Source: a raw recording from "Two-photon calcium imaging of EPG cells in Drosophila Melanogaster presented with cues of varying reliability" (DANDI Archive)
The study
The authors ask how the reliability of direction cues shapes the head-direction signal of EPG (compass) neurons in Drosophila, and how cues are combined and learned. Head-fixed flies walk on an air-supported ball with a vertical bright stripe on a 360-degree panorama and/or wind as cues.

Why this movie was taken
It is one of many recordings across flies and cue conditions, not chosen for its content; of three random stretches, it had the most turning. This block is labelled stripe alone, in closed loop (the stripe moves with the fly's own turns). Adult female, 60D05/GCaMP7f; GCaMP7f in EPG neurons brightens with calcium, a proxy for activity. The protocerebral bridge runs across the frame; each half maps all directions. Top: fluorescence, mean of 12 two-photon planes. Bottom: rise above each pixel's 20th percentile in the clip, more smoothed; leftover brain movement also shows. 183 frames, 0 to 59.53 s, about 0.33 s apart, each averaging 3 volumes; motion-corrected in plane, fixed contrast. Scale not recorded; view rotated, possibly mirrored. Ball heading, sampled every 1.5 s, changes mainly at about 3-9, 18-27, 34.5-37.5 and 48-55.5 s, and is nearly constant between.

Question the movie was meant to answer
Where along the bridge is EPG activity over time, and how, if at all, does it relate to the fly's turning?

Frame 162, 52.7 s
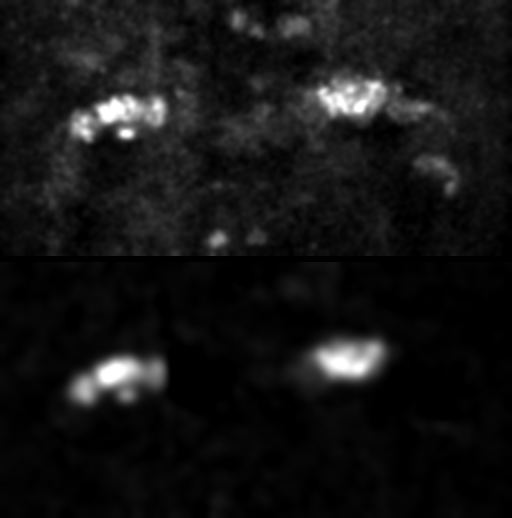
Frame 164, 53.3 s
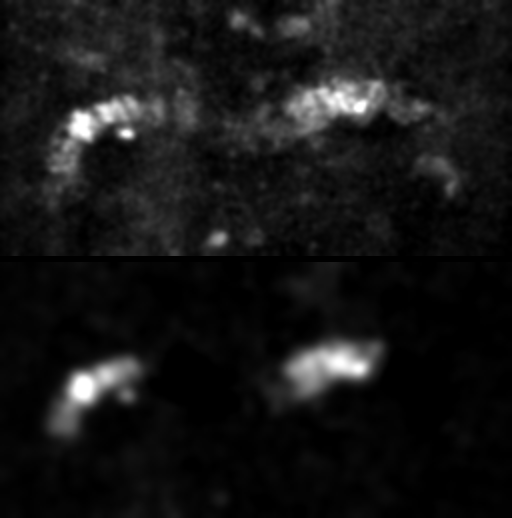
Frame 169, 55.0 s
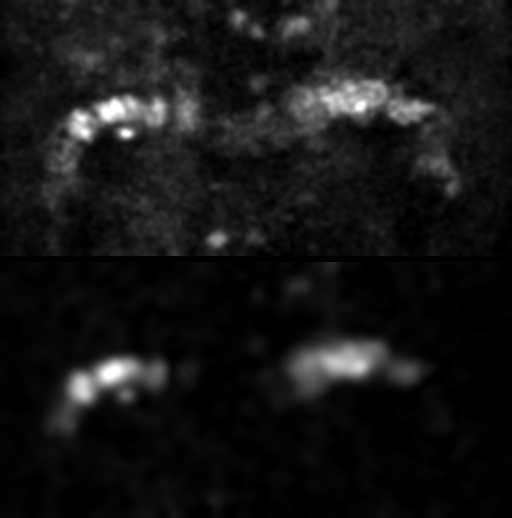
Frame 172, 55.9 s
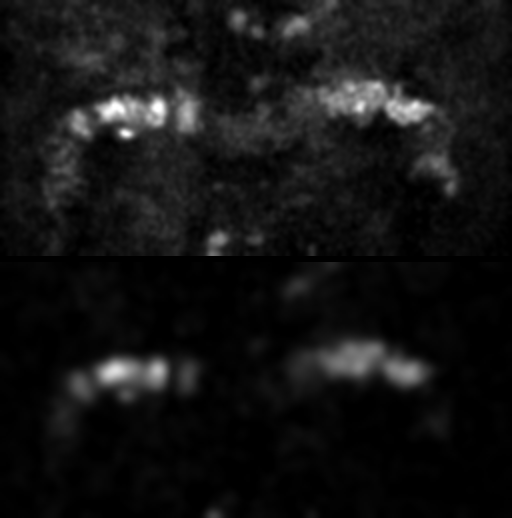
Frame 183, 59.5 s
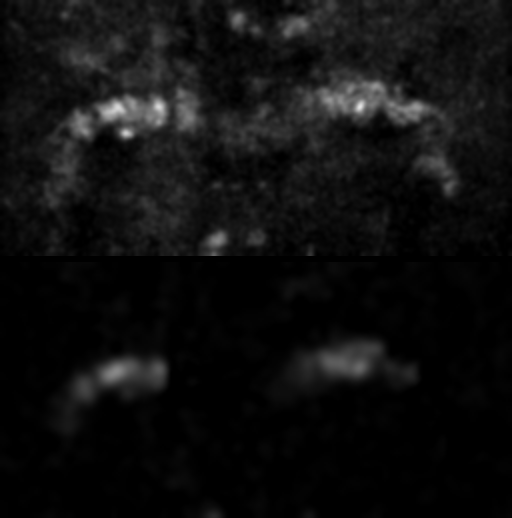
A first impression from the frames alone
The EPG bump slides back about 75 degrees while the recorded heading still creeps forward. Seen: from 54.0 to 55.9 s the lateral glomeruli dim, more medial glomeruli that had been silent regain calcium, and the opposite half shifts in the matching sense. Renewed calcium in neurons ahead of the slide cannot be indicator decay. Heading only goes from 232 to 245 degrees. Inference: this may be a visual correction. Heading 245 is equivalent to -115 degrees, which the fly passed between 25.5 and 27 s, when the bump lay nearer the off-midline glomerulus; the slide goes toward that earlier site but stops partway. It also stops near the pair that held the bump at 38-49 s, so pinning at a favoured site would fit too.

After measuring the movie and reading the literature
Fly compass slides back without a matching turn
Once, after one of four large turns in this recording, the activity marking a fly's sense of direction slid back about 70 degrees although the heading samples show no turn back; the cause could not be tested.

What could not be tested comes first: the stripe trace and full-rate heading were not available, so the cause is open, and one explanation I first favoured, a weak bump moving easily, failed its test.

What is seen is one event. EPG neurons carry the fly's compass as a bump of activity, copied in each half of the bridge. Between frames 166 and 172 the bump slid back -74 deg in one half and -68 deg in the other. Glomeruli that had gone quiet brightened again: left bin 4 from 196 to 375 raw units, left bin 3 from 165 to 298, 6-7.5 times the noise. Uniform decay gives no shift. Off-bridge spots moved less than a pixel and changed brightness without a left-right pattern, so in-plane motion, tilt or averaging are unlikely sources. Heading samples are 232 and 245 deg at the two ends, so a hidden reversal would also need a lag well over half a second. The bump broadened and halved in strength as it moved.

It is rare: 1 of 4 turn-then-still events here, and 0 of 17 in four other movies; the fifth had none. A different flat-heading excursion occurred in the same fly's stripe-and-wind clip.

The visual-correction reading lacks a stable map to correct towards. The same stripe position had the bump at 34 and later 156 deg. Three of four earlier rest-period maps predict the wrong end site; one, at 186 deg, fits the end at 182-203. The pass the first reader cited had the bump at 97-123 deg. Pinning cannot be judged from one landing.

My best guess, about 50%, is that the compass was not well anchored to the stripe in this initial block. Offset strength is lowest of six movies, 0.21 against 0.60-0.96, and 0.15 against 0.56-0.95 with moving samples only; gain is 0.30 against 0.74-1.15. Several results count against it. The same fly's well-anchored clip also had an excursion. Bump amplitude does not predict movement here (rho 0.05, 26 intervals), and in two other movies stronger bumps moved more. The opposite heading sign gives a higher offset strength here, 0.43. One other movie has a lower step-by-step correlation.

The source paper reports offset variability and poorly tracking individuals, leaves immobile periods out of its accuracy measure, and states that the bump is stable when the fly is still. The nearest opened paper measured drift in still flies in darkness, mostly near zero. What is left as new is one large case with a stripe present, in one fly.

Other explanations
1. Real reversal hidden between 1.5 s samples, plus lag: about 20%. For: a fast overshoot between 52.5 and 54.0 s fits the samples. Against: end samples alone leave -54 to -61 deg at lags up to 0.45 s, and quiet bins rise until about 55.9 s; best lag in the others is 0-0.4 s, except 1.2 s in weakly fitting rec_15981978. Full-rate heading is needed and was unavailable.
2. Visual correction to an earlier stripe map: about 15%. For: opposite to the turn, partial. Against: 3 of 4 rest-period maps disagree (predicted 279, 98-66 and 40 deg; one, 186, agrees with the end at 182-203). The reader's pass at 25.5-27 s had the bump at 97-123 deg, so the bump stopped 60-105 deg short, then moved away. Stripe trace unavailable.
3. Pinning at a favoured site: about 8%. End 182-203 against 156 deg at 40-48 s; it also rested near 43, 99 and 131 deg. One fly, one landing: untested.
4. Ball tracking slip: about 5%; not testable.
5. Decay, brain movement, display: about 2% together.

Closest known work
Nearest opened: PMC11537979 (Noorman 2024; passages opened). It measured EPG drift while flies stood still in darkness: strongly peaked at zero, no preferred sites. Same: bump change while still. Left as new: one unusually large post-turn slide with a bright stripe present, in one fly.
PMC5440168 (Turner-Evans 2017; passages opened): EPG drift and offset shifts in darkness; speculates that lower bump amplitude destabilises the compass when P-EN output is blocked. My amplitude test does not support that here.
PMC12724720 (octopamine preprint; passages opened): in a novel scene visual weights are predicted to be uninformative, so heading relies on error-prone integration until anchoring. Fits poor early anchoring; no single slide found in the passages read.
PMC9729112 (passages opened): bump often fails to track a rotated cue. Open loop.
PMC12321575 (source, passages opened): offset variability only.
PMC10060160 (not opened): drift and reorientation in mammalian head-direction cells.

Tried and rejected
Uniform indicator-decay null (0 deg). Motion and tilt checks on off-bridge spots. Decay removal with assumed tau 0.4-1 s: slide persists, later frames noisy. Lag scan 0-1.5 s: negative to 1.35 s, vanishes by 1.5 s. General post-turn slide-back rule: 1 of 4 here, 0 of 17 elsewhere. Earlier-map test: 3 of 4 disagree. Weak-bump cause, which I favoured in my first draft: not supported, withdrawn. Equal-length and hand-set bins agree on the slide.

